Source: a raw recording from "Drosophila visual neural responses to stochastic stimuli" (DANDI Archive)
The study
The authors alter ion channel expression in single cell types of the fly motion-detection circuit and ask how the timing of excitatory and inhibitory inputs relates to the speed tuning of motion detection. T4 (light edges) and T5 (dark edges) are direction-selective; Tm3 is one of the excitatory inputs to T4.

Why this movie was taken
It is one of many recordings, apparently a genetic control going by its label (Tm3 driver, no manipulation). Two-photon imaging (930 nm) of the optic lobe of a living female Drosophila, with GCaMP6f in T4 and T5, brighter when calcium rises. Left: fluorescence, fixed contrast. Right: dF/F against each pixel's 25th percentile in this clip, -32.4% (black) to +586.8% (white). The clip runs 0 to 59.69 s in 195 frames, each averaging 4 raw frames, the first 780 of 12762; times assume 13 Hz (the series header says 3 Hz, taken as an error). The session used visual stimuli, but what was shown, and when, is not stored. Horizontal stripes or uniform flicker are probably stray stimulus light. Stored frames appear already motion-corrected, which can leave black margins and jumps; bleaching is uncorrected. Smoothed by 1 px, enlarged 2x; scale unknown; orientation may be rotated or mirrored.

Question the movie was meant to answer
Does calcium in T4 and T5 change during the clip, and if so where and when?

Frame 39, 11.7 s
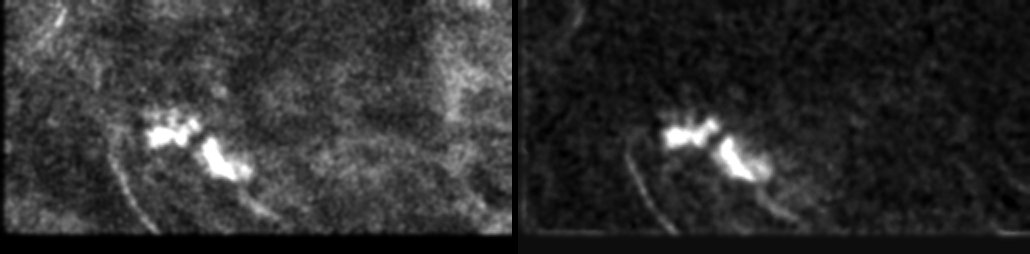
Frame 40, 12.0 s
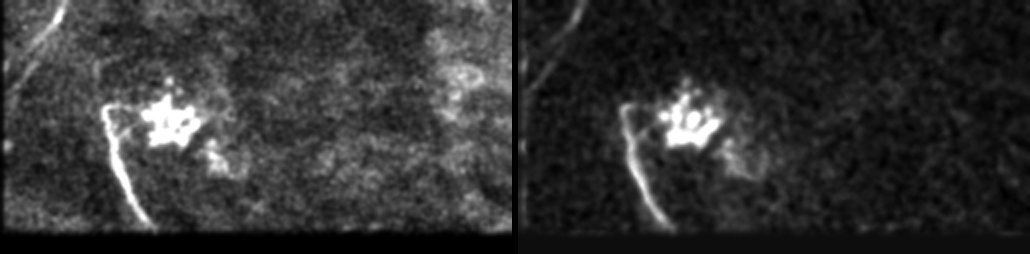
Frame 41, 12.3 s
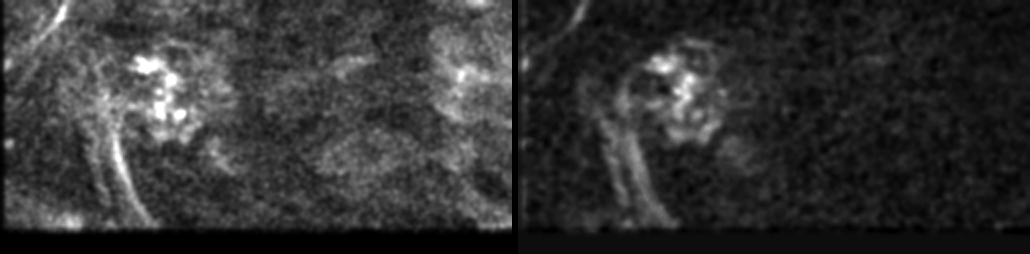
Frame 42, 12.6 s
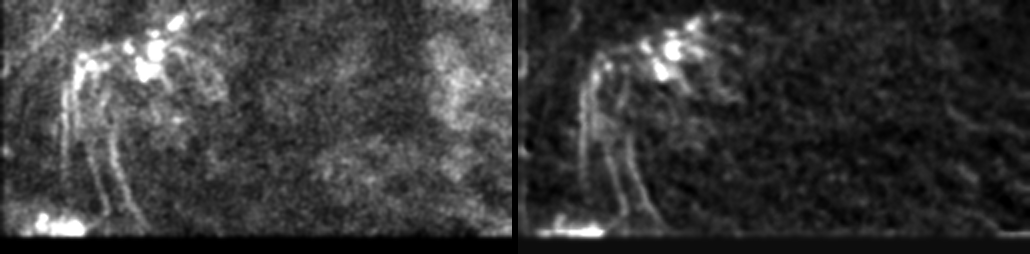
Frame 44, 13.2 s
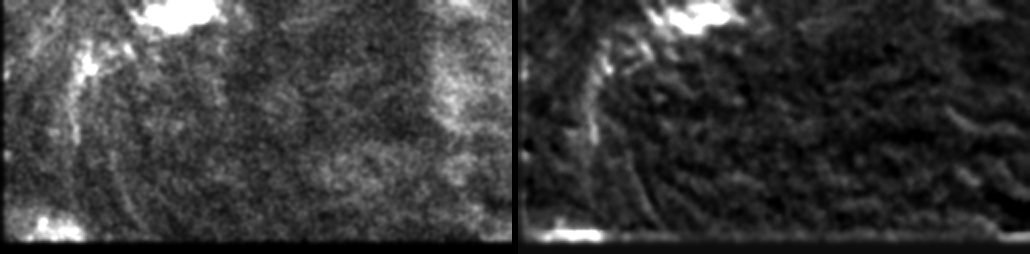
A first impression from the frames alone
The fibre bundle is activated in spatial order, and the order reverses when the sweep reverses. In the first sweep the innermost fibre brightens first (11.7 to 12.0 s), then neighbours beside it (12.3 to 12.6 s), then the outermost at 12.6 to 13.2 s. In the third sweep outer strands and a branched patch are active at 33.5 to 33.8 s, an inner fibre dominates at 34.2 s, and a weak trace still further inward is visible near the lower margin at 34.5 to 34.8 s. The notes described the first order but not the reversal. Columnar order in T4/T5 terminals is established; the frames suggest that it is kept within the axon tract too, and that axons used by both motion directions run mixed in one bundle. Calling the fibres axons is inference.

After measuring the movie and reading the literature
Fly motion fibres light up in map order
In one fly, the thin fibres beside the motion-sensing terminals light up one after another from inner to outer as activity sweeps one way; in the single sweep back, widely spaced fibres fire roughly in reverse, but two neighbouring fibres do not.

The claim that fibres reverse their order one by one is not supported. In the single reversed sweep, one of two shaft steps runs as claimed and the closest pair runs the other way, within error. The tests that would settle the biology cannot be run: there is no stimulus log, no z-stack, no cell identity, and only 780 of 12,762 raw frames.

What does hold is coarser. The motion detectors' terminals light up in waves, and thin fibres at their left light up too. After alignment on tissue away from the fibres, the first wave recruits four shaft strands from inside to outside, at frames 40.2, 40.8, 42.1 and 43.4; all three steps run outward and two exclude zero. A weak second wave repeats one pair. Quiet frames give no such peaks, and the order does not depend on alignment.

In the third wave, outer strands near the terminals peak around frame 111, middle ones near 112 and a faint inner trace at 113.5. That is a coarse reversal. But the outer strands are not detected in the shaft itself, one row band shows no reversal (rho -0.37), and the active centroid in the shaft does not move.

A second fly (rec_15983300) repeats the outward order in two of two steps; its reverse sweep offers one pair, whose inner member may be a terminal branch. One further fly shows no reversal, one cannot be tested for it, and two have no suitable fibres.

The fibre dominating the first wave (z over 36, partly clipped) is weak in the third (6.6), while the strand dominating the third (24.4) is silent at the first peak (1.2). Interleaved fibres of opposite direction preference would give this; so would different stimuli or a small focus shift.

Could processing create the result? Averaging four raw frames and smoothing cannot invent strands tens of pixels apart firing a frame or more apart, but they hide order between neighbours. Residual motion reaches 10 px and makes frame 111 ambiguous. A single plane may omit strands, and the excerpt supplies only one reversed sweep.

The nearest paper opened, PMC6797552, shows by electron microscopy that topology is mostly conserved within chiasm bundles, with neighbouring T4 or T5 cells sometimes several bundles apart. Coarse order with exceptions is what that predicts. What remains new is seeing it in activity, in one fly and partly in a second; the source paper could not be opened.

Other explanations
(1) Tissue shift making one fibre look like several: about 0.05. Shifts reach 10 px, but strands are 19-78 px apart, two are visible in one frame (41, 42, 112), and order survives alignment. Frame 111 stays ambiguous: the free-shift fit hits its 5 px limit.
(2) Order lies only in the fan into the terminals, not in the shaft: about 0.3. Against: sweep 1 is ordered in the shaft. For: in sweep 3 the outer strands are seen only near the terminals.
(3) Out-of-focus glow from terminals: about 0.03 for the thin shaft strands; higher for the faint u=78 trace and for offset 70 in rec_15983300.
(4) Strands are cell-body fibres, not axons: about 0.3 for some; T4 has both in the chiasm (PMC6797552).
(5) Different tissue in plane during the two sweeps, explaining the different dominant strands: about 0.15. The u=0 fibre stays in place in sweeps 1-3, which argues against it but does not exclude a small z shift.
(6) Different strength or polarity of stimuli rather than direction explains the strand preference: about 0.3; untestable without the stimulus log.

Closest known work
NEAREST: PMC6797552 (opened, passages), EM of the second optic chiasm. Same: topology mostly conserved within a bundle, fibres mostly parallel, medulla to lobula plate axons do not cross; T4 or T5 cells with neighbouring dendrites can still have fibres several bundles apart. Differs: anatomy only. What is left as new is the order seen in activity, with local exceptions.
PMC5047565 (opened, passages): calcium imaging of T4/T5 terminals as topographic maps for motion directions. Differs: terminals, no sequence in fibres.
PMC12724164 (opened, passages): the nearest neighbour of a T4/T5 dendrite root is usually the opposite-direction subtype. Compatible with interleaving, but about dendrite roots.
PMC5582866 and PMC10654506 (not opened, abstracts): T4/T5 subtype tuning; functional retinotopy of axon terminals in mouse.

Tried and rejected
A first straightening was discarded because terminals captured the centreline above row 147; its sweep 3 rho of -0.14 comes from that faulty axis. Peak-list correlations failed in both sweeps: sweep 1 rho -0.63, p 0.07 (9 peaks), sweep 3 -0.63, p 0.37 (4 peaks); they mix position jitter with repeated detections and were replaced by strand centroids with intervals. In a check the shaft centroid did not move in sweep 3 (u 15, 14, 17). Pixel correlations are descriptive only. Earlier draft wording that sweep 1 was unsaturated was wrong: the main fibre is 36% clipped at frame 40. Needed but impossible here: stimulus log, z-stack, single-cell labels, the full 12,762 raw frames.

